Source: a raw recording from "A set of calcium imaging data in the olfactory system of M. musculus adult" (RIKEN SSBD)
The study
In vivo two-photon GCaMP imaging of the adult mouse olfactory system (sensory neuron cell bodies, their axon terminals in glomeruli, and mitral/tufted cells), comparing activity under different nasal airflows and during odors at several dilutions.

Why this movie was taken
It is one of many trials in a series with guaiacol or acetophenone under continuous or periodic airflow. Here the label indicates guaiacol 1:1000 with continuous airflow in place of sniff pulses; the odor itself may be pulsed. The signal is thought to come from mitral/tufted cell dendrites in glomeruli (inferred); the GCaMP variant is not recorded. Both panels show the same 509 x 24 µm strip, 0.66 µm per pixel. Top: fluorescence in gray. Bottom: dF/F against the mean of 47-52 s, blurred by 4 µm: black no change, red +30%, yellow +80%, white +150% or more, blue -25%, cyan -50%. The 207 frames, 0.106 s apart (each the mean of 3 scans), cover 47.0-68.8 s of a 76 s recording. Odor onset is not recorded; about 54 s is inferred from other trials. Motion and bleaching are not corrected, and detector offset is not subtracted.

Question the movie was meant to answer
Does fluorescence along the strip change around the time of the odor under continuous airflow, and if so where, when and in which direction?

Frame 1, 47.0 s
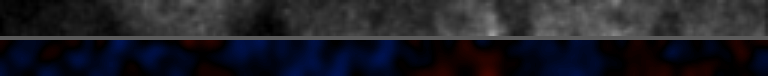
The strip probably crosses several glomeruli of the olfactory bulb, the spherical knots of neuropil where axons of sensory neurons expressing one odorant receptor meet the apical tufts of mitral and tufted cells. GCaMP, thought to be in those tufts, brightens as calcium enters through glutamate receptors and voltage-gated channels. Resting fluorescence outlines patches tens of micrometres wide, a plausible size for glomeruli, separated by darker gaps that may hold unlabelled periglomerular cells or vessels.

In other work, sniffing delivers odor in pulses and also drives many sensory neurons mechanically, so the bulb's activity follows breathing. Periglomerular and short-axon cells add inhibition within and between glomeruli, so a mitral or tufted cell can be excited or suppressed. Steady airflow removes the sniff pulses, and the trial asks how guaiacol is represented without that rhythm.

The tufts now appear to be at baseline, about 7 s before the inferred odor onset. Calcium signal departs by only a few percent from its reference: slightly low over much of the strip, slightly high around the patch whose edge holds the brightest resting spot. These shallow differences may be spontaneous or airflow-driven activity, but photon noise or small tissue movement could produce them, and one frame cannot separate these.

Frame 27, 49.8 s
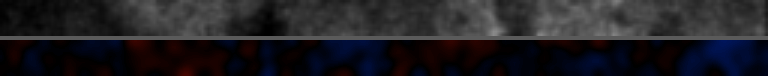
The tufts stay at rest, and no glomerulus-sized patch starts a sustained calcium rise or fall. Averaged over a patch, departures stay within about 5%, come and go within about half a second and change sign in the same place. The patch at the end of the strip farthest from the dimmest tissue, for example, is slightly high at 49.3 s and slightly low at 49.8 s. That dip is not evidence of inhibition, because the reference is the mean of this same baseline period.

The slight elevation around the bright-edged patch at 47.0 s had gone by 47.4 s, so it was not a standing difference. At 48.0 s, some fluctuations spanned much of a resting patch while the neighbouring patch went the other way. That could be brief shared input to the tufts of one glomerulus, but noise or slight motion remains possible. No regular breathing-like rhythm stands out. The resting outlines hold steady, so a later odor response should exceed this flicker and persist.

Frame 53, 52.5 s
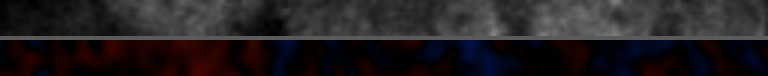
The tufts are still at rest, and no glomerulus shows a rise or fall that stands apart from the baseline flicker. The broad patch with the highest average resting signal drifts to about 2-4% above reference at 51.6-51.9 s and to about 3% below it at 52.0 s, and the bright-edged patch beside it is 2-5% low from 52.0 to 52.5 s. Such excursions still last only about half a second. Spontaneous bursts in mitral and tufted cells sharing a glomerulus could produce them, but so could photon noise or slight tissue movement.

At 52.5 s the patch beside the dimmest tissue is about 4% high, having been about 2% low at 52.1 s. The rise also extends weakly into the dim tissue, so it does not clearly belong to one glomerulus. It comes before the inferred odor onset and is far below 30%, so it is not evidence of a guaiacol response unless it grows and persists.

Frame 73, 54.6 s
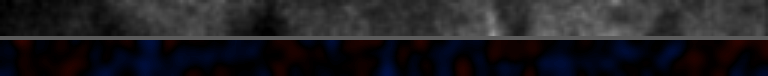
The tufts stay near baseline, and no glomerulus shows a response to guaiacol by 54.6 s, about half a second past the inferred onset. The slight rise beside the dimmest tissue at 52.5 s had turned slightly negative by 52.8 s. Both values are within about twice the usual flicker, so noise or small tissue movement could explain them as well as a brief calcium transient.

The patch across the dark gap averages about 3% above reference from 52.8 to 53.8 s, peaking near 5% at 53.6 s, when the brightest patch and the far end were also slightly high. This is the longest departure so far. It faded by 53.9-54.0 s, and the brightest patch was about 3% low at 54.3 s. Brief shared input is possible, but so is motion, and the dip is too short-lived to call inhibition.

The lack of response does not yet mean these glomeruli ignore guaiacol. The onset is uncertain, and odor delivery, receptor transduction and the indicator's rise all add delay.

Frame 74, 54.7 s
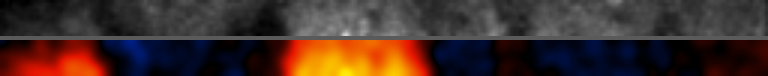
Two glomeruli switch on almost together, each probably as guaiacol-sensitive axons release glutamate onto its mitral and tufted cell tufts and calcium enters. Calcium signal was at baseline at 54.6 s. By 54.7 s it is up by about 55% on average in the patch across the dark gap, about 90 µm wide, and by about 20% in the dim tissue at the strip's end. That dim tissue therefore contains responsive, labelled neuropil.

Resting fluorescence brightens too, and the rise has sharp borders while the patch between stays near baseline. Tissue movement would hardly produce that, so this is the first clear response. Tufts in one glomerulus share receptor input and are electrically coupled in other work (PMC12637039), which could explain such uniform recruitment within about 0.1 s.

The timing fits odor, about 0.7 s after the inferred onset, but one frame cannot exclude a spontaneous burst. Slight dips of about 3% in neighbouring patches are no larger than baseline flicker, so lateral inhibition is not shown.

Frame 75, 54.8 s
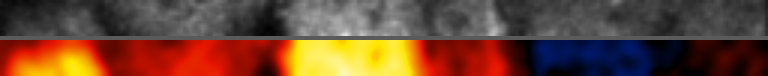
Guaiacol-like activation now spreads to more glomeruli. The first two still climb: calcium signal in the strong patch across the dark gap goes from about 55% to 96% on average, and in the dim end tissue from about 20% to 50%. The patches flanking the strong one, about 3% below baseline at 54.7 s, jump to about 20-25%.

Their tufts probably receive weaker or slightly later receptor input, or are recruited through external tufted and short-axon cells. Scattered light from bright neighbours is a poor explanation for most of this, because the patch between the two early responders was slightly low while both were already bright, and its rise is strongest well inside its own borders. Such coordinated recruitment makes odor likelier than a spontaneous burst in one glomerulus.

The broad patch beyond, which has the highest average resting signal, falls to about -7%, lower than in any frame before the odor, while the far end rises by only 5%. These different directions argue against a strip-wide artifact. The fall is a first hint of suppression, but one frame cannot show whether it will last, or whether inhibition or lost excitation causes it.

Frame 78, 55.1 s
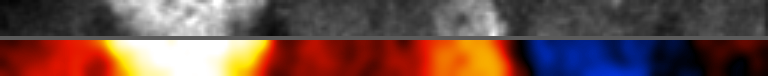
The glomeruli are now active in sequence, each reaching its calcium peak at its own latency. Signal in the early glomerulus across the dark gap drops from about 96% to 17% in 0.3 s, and the dim end tissue fades from about 50% to 23%. The neighbour between them climbs from about 24% to over 150% in its core by 55.0 s and has only begun to ease at 55.1 s. The intermediate glomerulus on the early one's other side, with the bright resting edge, reaches about 56% and levels off.

Receptor inputs with different latencies could set this order; in other work, glutamate transients onto mitral/tufted tufts differ between glomeruli in onset and duration (PMC8059884). Periglomerular inhibition may cut the early burst short, but a brief odor pulse would also do so. The fast fall shows that the indicator can follow changes within a few tenths of a second.

The patch beyond has deepened to about -13% within steady borders, well outside the flicker of about 2%. Lateral inhibition of tonically active tufts could do this. So could reduced receptor input, since suppressed mitral/tufted calcium was nearly always accompanied by reduced glutamate in that same work.

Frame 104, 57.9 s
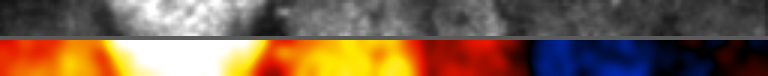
The excited glomeruli pulse in step, so their tufts receive a train of brief volleys rather than steady drive. Calcium in the early glomerulus rises to about 70-85% at 55.5, 56.1, 56.6, 57.3 and 57.9 s and falls to about 5-17% between, making 57.9 s its sixth peak. The upstrokes come every 0.6 s. The neighbour swings between about 70-85% and 150-165%, peaking about 0.1 s later, and the dim end tissue between about 15% and 50%.

No such rhythm was detectable before the odor, so neither steady airflow nor ongoing breathing alone was driving it. Odor pulses on a clock are the likeliest source; the series uses the same 0.6 s period for artificial sniffs, and in other work mitral and tufted cells can follow odor pulsed at 2 Hz (PMC9145232).

The intermediate glomerulus pulses more shallowly, and its peaks decline from about 62% to 24%, as adaptation or growing inhibition would produce. The suppressed patch follows too, deepening to about -13% just after each early peak and easing to about -7 to -9% between most volleys. Fixed borders make motion unlikely; rhythmic inhibition or a pulsed loss of receptor firing would fit.

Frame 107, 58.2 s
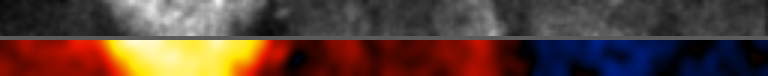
The strongly driven glomeruli run down after the sixth volley, so excitation of their tufts has probably lapsed between odor pulses. In 0.3 s, calcium signal in the early glomerulus across the dark gap falls from about 72% to 10%, the dim end tissue from about 50% to 19%, and the neighbour between them, which is still near its peak at 58.0 s, to about 100%.

The early glomerulus loses about a third to nearly two-thirds of its signal in each 0.1 s step, so its tufts have probably almost stopped firing. The neighbour falls later because its peak comes later, not necessarily because it keeps more input.

This is the phase of the cycle at which earlier troughs fell, which favours a gap between pulses. Odor offset would look the same at this moment, but a separate wave of inhibition is not needed. The intermediate glomerulus drops with them, from about 23% to 18%. The suppressed patch holds near -13% until 58.1 s and then eases to about -7%, so its suppression relaxes as the volley ends, with a short delay.

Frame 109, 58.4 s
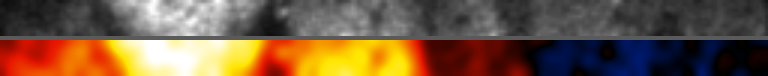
The early glomerulus across the dark gap is driven again on schedule, as a seventh volley of excitation, probably receptor input, reaches its mitral and tufted tufts. Its calcium signal climbs from about 10% to 38% in 0.1 s and to about 72% by 58.4 s, within its usual borders. Its neighbour still falls, from about 100% to 76% at 58.3 s, and only then rebounds to about 120%, exceeding 150% in part of its core. The dim end tissue rises in that second step, to about 38%.

The early glomerulus thus leads its neighbour by about 0.1 s, as at response onset, which supports a shared drive read out with glomerulus-specific latencies. The upstroke follows the previous one by 0.6 s, so the trough at 58.2 s was a gap between volleys rather than odor offset.

The intermediate glomerulus slips to about 12%, which is the bottom of its own, later cycle and need not be inhibition by the early one. The suppressed patch eases to about -1% at 58.3 s and is back near -6% by 58.4 s, so its suppression nearly lifts between volleys and is then renewed.

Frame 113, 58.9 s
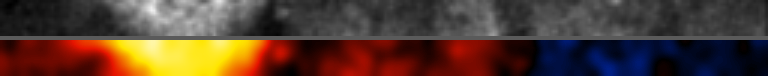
The seventh volley ends and the tufts clear their calcium in the same order in which they filled, so each pulse is a brief burst. The early glomerulus across the dark gap falls first, from about 72% at 58.4 s to 40% at 58.6 s and 17% by 58.7 s, then nearly levels off at 12%. Its neighbour is still filling to above 150% in its core at 58.6 s, and only then drops, to about 83%. The dim end tissue peaks near 46% at 58.5 s and falls to about 14%.

The early glomerulus leads on the fall as well as the rise, which fits a shared input with a fixed order of latencies better than inhibition arriving everywhere at once. It stays above half its height for about 0.3 s and the neighbour, with its higher trough, spends about 0.4 s above its midpoint, so their bursts differ somewhat in length as well as timing.

The intermediate glomerulus follows weakly and late, from about 12% to 22% at 58.7 s and back to 14%. The suppressed patch follows with the opposite sign, from about -6% to -12% at 58.6 s and back to -6%. Lateral inhibition engaged by each volley or a pulsed loss of receptor firing could produce that.

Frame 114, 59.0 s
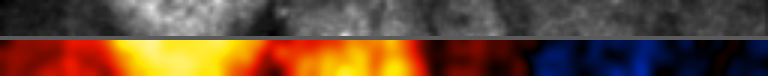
The early glomerulus across the dark gap fires an eighth time, as another nearly synchronous volley reaches its mitral and tufted cell tufts. Its calcium signal jumps from about 12% to 59% in 0.1 s, with resting fluorescence brightening and a sharp border against the intermediate glomerulus. Its neighbour has barely changed, at about 85%, and the dim end tissue rises only from about 14% to 21%, so the early glomerulus again leads.

This upstroke comes 0.6 s after the last, like all those before it. Such regularity favours odor pulses on a clock, even though the airflow is continuous. Residual breathing and intrinsic bursting would be expected to vary more, and neither produced a matching rhythm before the odor.

The intermediate glomerulus dips from about 14% to 10% as the early one fires. Its own peaks come nearly 0.2 s after the early one's, so this is the low point of its cycle, and fast lateral inhibition is not needed to explain it. The suppressed patch is near its shallowest, about -6 to -7%, because this volley has only just begun.

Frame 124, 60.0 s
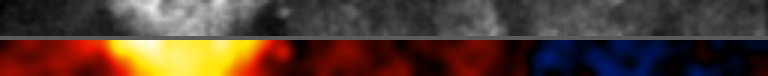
The glomeruli complete one volley and pass through a ninth, with receptor input still probably arriving in clocked odor pulses. Calcium signal in the early glomerulus falls from about 71% at 59.1 s to 13% at 59.4 s, returns to about 70% at 59.6 s and drops to 9% by 60.0 s. Its neighbour peaks about 0.1 s later, near 150% at 59.2 s and 146% at 59.8 s, with a trough near 70% at 59.5 s. The dim end tissue joins each volley more weakly.

Glomeruli now differ clearly in how they adapt. The early one and its neighbour still reach about 85-90% of their second-volley peaks, while the intermediate glomerulus reaches only 16-19%, less than a third of its 62% at 55.6 s. Adaptation of its receptor axons, or inhibition that builds up there, could do this; adapting and sustained glutamate inputs side by side are known from other work (PMC8059884).

The suppressed patch deepens to about -14% at 59.3 s and -12% at 59.8 s, late in each volley, and eases to about -5 to -6% in the troughs. Suppression is thus still renewed by each pulse, through delayed inhibition or loss of receptor input.

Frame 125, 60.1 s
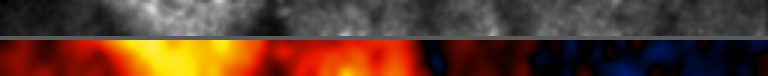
The early glomerulus across the dark gap starts a tenth volley, probably as synchronous receptor input depolarises its mitral and tufted cell tufts. Its calcium signal jumps from about 9% to 36% in 0.1 s across its full width, and resting fluorescence brightens. The neighbour is still clearing calcium, from about 90% to 69%, and the dim end tissue stays near 15%, so the early glomerulus again leads.

This upstroke follows the last by 0.6 s, so the train has kept the same interval for more than 5 s. That constancy fits odor pulses on a fixed clock better than breathing or intrinsic bursting, which usually drift.

The intermediate glomerulus slips from about 11% to 7%, the low point before its own late and now small peak, so this repeated dip does not by itself show fast lateral inhibition. The suppressed patch eases from about -5% to -2%, shallower than in most earlier troughs. Whatever suppresses its tufts has nearly let go between volleys and has not yet followed this one.

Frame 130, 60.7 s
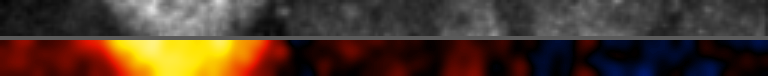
The tenth volley runs its full course, and the suppressed patch follows it again, though less deeply. The early glomerulus peaks near 71% at 60.2 s and empties to about 5% by 60.7 s, so little drive remains in its tufts. The neighbour peaks near 140% at 60.3-60.4 s and falls to about 76%. The dim end tissue rises to about 42% and falls to 13%, and the intermediate glomerulus reaches only 12% before returning to 7%.

The suppressed patch deepens from about -2% to -11% by 60.4 s, while the neighbour is at its peak and 0.2 s after the early glomerulus peaks, then returns almost to baseline by 60.7 s. Inhibition recruited by the volley, perhaps through short-axon and periglomerular cells, could give that delay, and so could a slow receptor response to each pulse. Its troughs were about -13% earlier, so the suppression may be weakening.

The neighbour's level of about 76% is close to its earlier troughs. Those troughs fell where the next volley began, so they need not mean that steady input persists between volleys.

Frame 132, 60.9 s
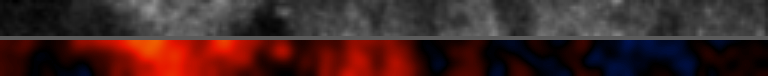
The next volley fails to arrive, so the odor pulses have probably stopped. At the 0.6 s interval kept until now, the early glomerulus across the dark gap should have fired again near 60.7 s, but its calcium signal only creeps from about 5% to 15%. The neighbour falls without interruption, from about 76% at 60.7 s to 46% and then 26% at 60.9 s, far below any earlier trough since its recruitment. The dim end tissue drops from about 13% to 4%.

The neighbour loses two-thirds of its signal in 0.2 s, so slow indicator clearance is not what held it near 70-80% between volleys. Its decline was simply cut short each time by the next volley, and now nothing cuts it short.

The small rise in the early glomerulus may be weak residual drive, but it is no more than a fifth of a normal volley. The suppressed patch lies within about 1% of baseline, so its suppression has lifted along with the excitation. One missed beat could still be a pause, and only a continued absence of volleys would settle it.

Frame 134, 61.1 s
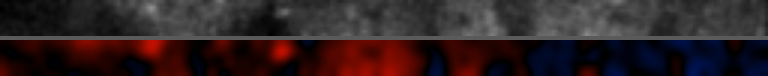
The neighbour's odor-driven excitation collapses almost completely, so its tufts have probably lost their excitatory drive. Its calcium signal falls from about 26% at 60.9 s to 15% at 61.0 s and 5% at 61.1 s, apart from small spots that stay higher. The dim end tissue stays near 4%, and the intermediate glomerulus at 4-7%.

The early glomerulus across the dark gap eases from about 15% to 11% and recruits no one. Its last upstroke was about 0.9 s ago, half as long again as the interval that held throughout the train. An end to the odor pulses would explain both the missing volley and the neighbour's uninterrupted fall; a longer pause in delivery remains possible. Adaptation is a poor explanation, because the volleys were still large until they stopped.

The suppressed patch stays within about 3% of baseline. That is close to flicker, so neither rebound nor lingering suppression can be claimed here. A similar small dip at the far end is no larger than noise.

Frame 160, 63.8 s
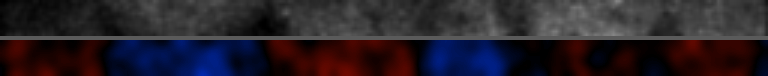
The odor-driven volleys have stopped, so the guaiacol pulses probably ended between 60.2 and 60.7 s, after ten pulses in about 6 s. Neither strongly driven glomerulus fires over the next 2.7 s, more than four times the interval of the train. The rhythm evidently needed odor.

The neighbour goes from near baseline to about -5% by 61.5 s and stays near -6 to -8% within its own borders. Its tufts probably fire below their resting rate, through after-hyperpolarisation, lingering inhibition or adapted receptor axons. Bleaching or drift could contribute, but the early glomerulus across the dark gap stays positive, easing from about 12% to 9%, so a uniform loss does not explain it.

The suppressed patch, almost back to baseline as the volleys ended, dips again to about -5% at 61.7-62.5 s and recovers by 63.3-63.8 s. This second dip is small, about twice the flicker, but sustained; slow inhibition or adapted input could cause it. The intermediate glomerulus sinks gradually, from about 3% at 61.1-61.6 s to -3% at 62.9 s and -7 to -9% by 63.8 s, too recent to call lasting.

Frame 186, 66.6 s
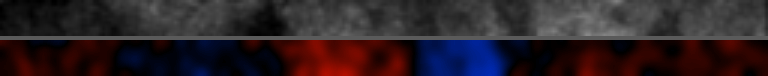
Post-odor suppression now shifts between glomeruli: the neighbour's tufts regain their resting calcium while the intermediate glomerulus sinks further. The neighbour climbs from about -7% to within about 3% of baseline on average by 65 s and stays there to 66.6 s, so its undershoot lasted roughly 3-4 s. Reversal argues against bleaching and fits receptor axons recovering from adaptation or fading inhibition.

The intermediate glomerulus, between the early and formerly suppressed ones, goes from about -9% to -12 to -13% within fixed borders, so its late drop is lasting and still deepening. Slow inhibition, adapted receptor axons or reduced airflow-driven input could hold its tufts low, though out-of-plane drift is not excluded.

The early glomerulus stays positive, at about 10% until 64.5 s and then about 5%. It rises to 12% across its width at 66.6 s, a small rise that one frame cannot separate from spontaneous or airflow-driven firing. The formerly suppressed patch creeps to about 5% above baseline. No odor-sized volley appears, further supporting an earlier end of the odor.

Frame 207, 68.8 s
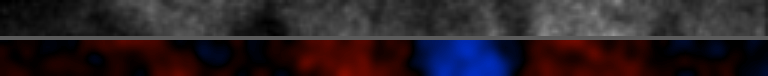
Most glomeruli settle near rest, but the intermediate one, between the early and formerly suppressed glomeruli, stays low. Its calcium signal holds near -11 to -15% within fixed borders, more than 5 s after its late drop and with no sign of recovery. Its tufts probably still receive slow inhibition, or have lost tonic or airflow-driven receptor input, which in other work supports much of the bulb's basal activity (PMC13116878). Its unchanged outline and internal texture make lateral movement unlikely. Drift in depth could mimic the fall, but a repeat of this trial shows the same late drop in the same glomerulus, which favours physiology.

The early glomerulus slips from about 12% to 6% by 66.8 s and then hovers near 2-8%, so its brightening at 66.6 s was brief. The formerly suppressed patch stays about 5% above baseline; weak rebound firing is possible, but so are flicker or drift. The neighbour's tufts remain near rest.

No volley returns more than 8 s after the last, which strengthens the case that the odor ended soon after it. Guaiacol thus probably evoked fast, pulsed excitation in some glomeruli and slower suppression in others, with the late suppression outlasting the odor.

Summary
Each glomerulus combines axons of one receptor type with mitral/tufted tufts, where GCaMP probably reports calcium. Tufts stayed near baseline, without detectable rhythm, from 47.0 to 54.6 s. At 54.7 s the early glomerulus and dim end tissue brightened. The neighbour between them followed at 54.8 s and exceeded 150% in its core by 55.0 s, probably as guaiacol-sensitive axons released glutamate. From 54.7 to 60.2 s the early glomerulus fired ten volleys 0.60 s apart, with the neighbour lagging by about 0.1 s. The intermediate glomerulus pulsed weakly and late, its peaks declining from about 62% to 12%. The patch beyond it pulsed downward, to about -13% after each volley, as lateral inhibition or lost receptor input could produce. The eleventh volley, due near 60.7 s, never came, so odor pulses probably ended between 60.2 and 60.7 s. The neighbour then dipped to about -7% and recovered by about 65 s; the suppressed patch dipped again slightly and recovered by 63.8 s. The intermediate glomerulus sank from about 62 s and was still about 15% low at 68.8 s.

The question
Yes: fluorescence changed in both directions, glomerulus by glomerulus. The frames at 54.6 and 54.7 s bracket onset, about 0.7 s after the inferred odor time. Those at 54.8 and 55.1 s show increases in the early glomerulus, neighbour, dim end tissue and intermediate glomerulus, while the patch beyond decreased; the far end barely changed. The frames from 55.1 to 60.7 s show the regular volleys, and 60.7-61.1 s their end. A repeat guaiacol trial gives nearly the same pattern, while acetophenone gives a different one: it suppresses the neighbour and repeatedly excites the patch guaiacol suppressed. Odor is therefore the likely cause, although its timing is unrecorded and no blank trial was examined. Small decreases remain vulnerable to drift in depth, and uncorrected detector offset makes amplitudes hard to compare.

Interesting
First, excitation pulsed every 0.60 s (SD 0.016 s) despite continuous airflow. The same rhythm appears in the repeat and with acetophenone, but not before or after the odor. Trials with periodic airflow show it throughout. Clocked odor pulses are the likeliest source; breathing and local bursting fit poorly, though pressure pulses from the odor valve are possible. Recording valve state and odor concentration, with odor-free pulses as a control, would settle this.

Second, glomeruli kept a fixed order in every cycle: the dim end tissue lagged the early glomerulus by about 0.07 s, the neighbour by 0.12 s and the intermediate one by 0.17 s. The repeat gave nearly the same delays. Receptor affinity or local circuitry could set this order, since inputs to tufts already differ in latency in other work (PMC8059884). Faster imaging of axons and tufts across concentrations would test whether it is inherited from receptor input.

Third, suppression had two time courses: one patch fell with each pulse, while the intermediate glomerulus was excited, adapted and then fell after the probable offset. Both recur in the repeat, so I am fairly confident of the changes, less so of mechanism. Lateral inhibition is possible, but suppressed mitral/tufted calcium usually accompanies reduced glutamate (PMC8059884). Imaging glutamate and calcium together, with airflow-off controls and GABA receptor block, would test it.

